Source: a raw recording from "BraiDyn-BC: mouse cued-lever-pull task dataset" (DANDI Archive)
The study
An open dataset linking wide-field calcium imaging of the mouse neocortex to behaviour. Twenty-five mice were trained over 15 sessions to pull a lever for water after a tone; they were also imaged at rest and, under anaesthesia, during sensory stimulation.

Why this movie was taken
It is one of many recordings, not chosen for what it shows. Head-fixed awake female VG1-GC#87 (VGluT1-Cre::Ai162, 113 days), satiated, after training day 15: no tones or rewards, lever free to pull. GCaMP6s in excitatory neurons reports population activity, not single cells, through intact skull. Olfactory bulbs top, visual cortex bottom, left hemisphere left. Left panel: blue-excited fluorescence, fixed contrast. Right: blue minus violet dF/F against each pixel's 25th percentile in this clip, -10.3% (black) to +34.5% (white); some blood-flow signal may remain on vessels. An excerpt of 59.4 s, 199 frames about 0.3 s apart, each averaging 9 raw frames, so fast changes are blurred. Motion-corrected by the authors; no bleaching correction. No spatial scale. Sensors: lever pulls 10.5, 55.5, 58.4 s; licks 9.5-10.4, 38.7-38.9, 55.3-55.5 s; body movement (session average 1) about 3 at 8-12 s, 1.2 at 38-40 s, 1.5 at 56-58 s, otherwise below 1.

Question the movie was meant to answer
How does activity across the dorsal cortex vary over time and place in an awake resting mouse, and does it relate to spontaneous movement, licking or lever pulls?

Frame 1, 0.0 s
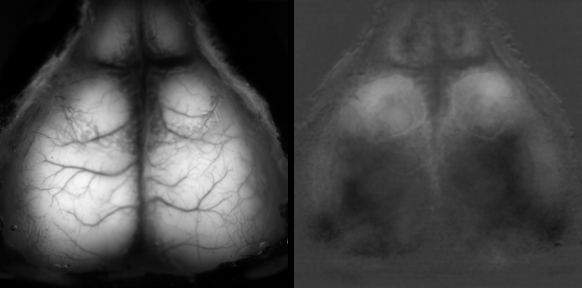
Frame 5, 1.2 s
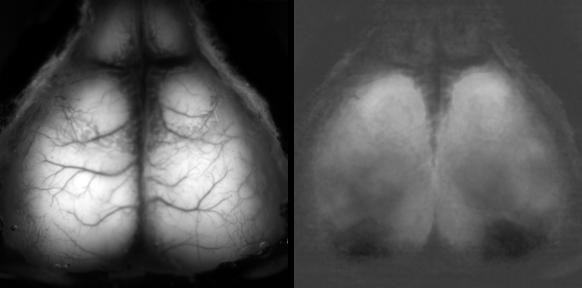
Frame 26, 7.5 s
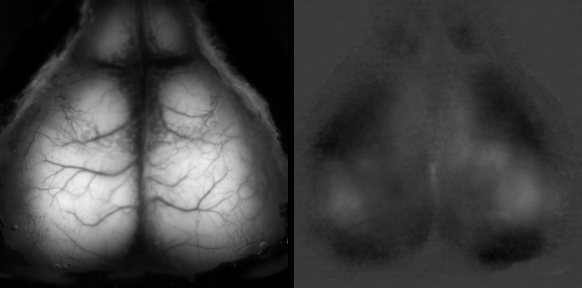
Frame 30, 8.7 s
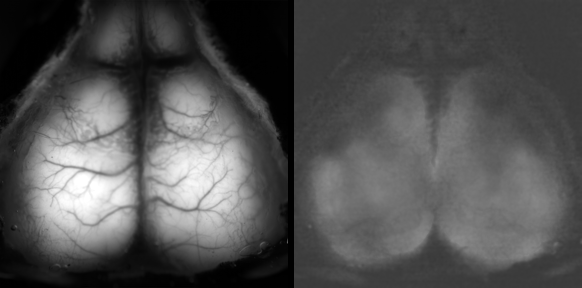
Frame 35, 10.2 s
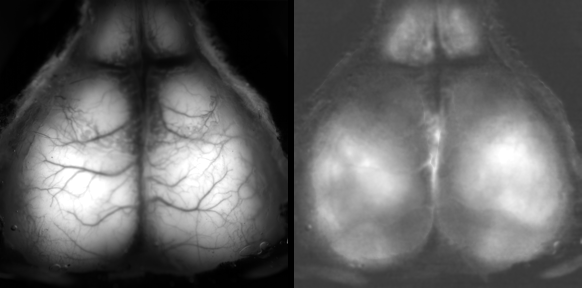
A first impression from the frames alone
The resting repertoire appears to switch from barrel-medial motor to visual-limb-bulb patterns. Seen: before about 26 s, barrel and medial motor cortex repeatedly pair (1.5, 8.1, 18.6-19.2, 23.7 s), visual cortex often dips below baseline, and the bulbs stay near or below baseline outside the movement bout. From 27.0 s visual cortex is often the most active area (27.0-30.9, 37.2, 40.5, 50.7-52.5 s), limb bands recur, the bulbs brighten repeatedly, and strong barrel-motor pairing is nearly absent (only a faint echo at 34.8 s). No recorded lick, pull or strong movement marks the change. Inference: a slow change in arousal, eye state, whisking or breathing may select which networks occur. Slow blood-flow or bleaching drift could bias baselines but would not easily change which areas activate together.

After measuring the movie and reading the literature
Resting mouse cortex shifts its favoured activity patterns
In one minute of rest in one mouse, activity across the brain surface moved after about 26 seconds from favouring whisker and nearby movement areas towards favouring vision, limb and smell areas; the cause is untested, though a change in alertness is the likeliest.

The test that would settle this, aligning the change with pupil, whisker and breathing records, cannot be run here. What follows is one transition in one mouse.

At rest, groups of cortical areas light up together and fade within seconds. The first reader thought the set of groups changed near 26 s. With overall brightness removed, a scan not told where to look chose 26.4 s as the best division (p about 0.02 against signals of matched slowness, uncorrected). It survives masking the midline vein, removing the movement bout, changing the baseline and dropping clipped frames. Before, barrel and medial motor cortex are high and the bulbs quiet outside the bout; after, visual cortex is 8.2% instead of 1.6%, and the bulbs 4.6% instead of about 0. Fast fluctuations shrink in barrel and motor cortex and grow in the bulbs, but are unchanged in visual and limb areas.

So the shift is real in this clip, but it is not a new repertoire. Barrel and medial motor cortex stay coupled (0.65 and 0.68), and much the same fast maps recur on both sides. Visual cortex led briefly at 14-17 s and barrel again at 47-49 s. The networks are used in different proportion.

Why is open. Bulb activity follows body movement here (0.73), the source paper says bulb and visual cortex follow pupil size in the task, and voltage imaging shows arousal first exciting visual cortex while only hyperpolarising barrel cortex. These favour arousal or orofacial behaviour. Against it, load rises about 5 s after the switch, removing it weakens the split only slightly (p=0.07), barrel activity rises with load in all 5 other movies, limb activity is unrelated to load outside the bout, and published medial frontal activity rises with pupil. I give arousal about 45%.

A slow chance wander is nearly as credible, about 35%: only 1 of 5 other movies has a comparable nominal split, and one minute was cut from ten. Blood flow may contribute, since the sinus dims and the visual rise is slow only, but it does not readily explain opposite directions or changed fast amplitudes. Detrending cannot decide, because it erased a planted step too.

The bulb against visual-minus-whisker-motor relation repeats in 2 of 5 other movies and fails in 3. State-dependent reorganisation of resting cortical activity is already published, most nearly in PMC10592480. What is left is a single example worth checking in the authors' face and pupil videos.

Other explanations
1. Slow spontaneous fluctuation that looks like a switch in one minute (about 35%). FOR: uncorrected p about 0.02, one transition, reversals at 14-17 and 47-49 s, 4 of 5 movies without a split, longest barrel-minus-visual run 14.1 s against 6.6-12.6 s elsewhere. AGAINST: near-exclusive clusters and changed fast amplitudes.
2. Blood-flow or bleaching drift as main cause (about 12%). FOR: the midline sinus dims (raw 1.07 to 0.94 of mean, corrected 8.6 to 1.3%), correction is a simple subtraction, and the visual rise is slow only. AGAINST: areas move in opposite directions; split survives midline masking; barrel, motor and bulb fast amplitudes change. No violet trace was available to test it directly. Linear detrending removes the split but had 0% power for a true step, so it decides nothing.
3. Eye opening or gaze (about 5% alone): not testable here; would not explain bulb or whisker-motor changes.
4. Processing (about 3%): averaging 9 raw frames blurs but cannot create a sustained shift. The baseline affects the ranking of areas, not the split. Black clipping reaches 49% of cortex at 12.9-13.5 s only, and dropping those frames keeps the split (p=0.028). Shift at most 0.16 px. Excerpting is the real weakness: one minute of ten can make a slow wander look like a switch.

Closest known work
Nearest: PMC10592480 (passages opened): wide-field calcium in awake mice; correlation patterns differ between locomotion, initial and sustained rest and follow arousal. Same: cortex-wide patterns at rest change with state. Differs: running mice, many sessions, correlations, mainly anterior-lateral frontal cortex; no bulb or whisker-motor against visual contrast in passages read.
PMC5883328 (passages opened): arousal first depolarises V1, only hyperpolarises barrel cortex. Same direction for visual and barrel; differs: voltage, running or pupil measured, no bulbs.
PMC11209646 (passages opened): pupil correlates with voltage in sensory-motor cortex through to V1 and in medial frontal cortex. Same: region-specific arousal; differs: medial motor goes the other way here.
PMC12307678 (source, passages opened): bulb and VISp follow pupil in the task; not rest.
PMC13345138 (abstract opening only): behaviour-dependent persistence of low-frequency network states; not opened.
Left as new: only this single bulb-visual against whisker-motor example at rest.

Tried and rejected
Raw, unnormalised activity: best split 11.7 s, after the bout, p=0.2. Linear detrending: no split (p 0.96-1.0), zero power. Skin-motion index: no step seen near 26 s, not calibrated. Vessel contrast in raw blue: 0.760 to 0.755. Barrel-motor uncoupling: rejected. Bulb-visual axis as a general rule: rejected, 2 of 5. Limb recurrence as a plain load effect: not supported outside the bout (0.01), although peaks near 39 and 55.5 s coincide with licks or a pull. Literature searches for the same axis: none found, open papers only.

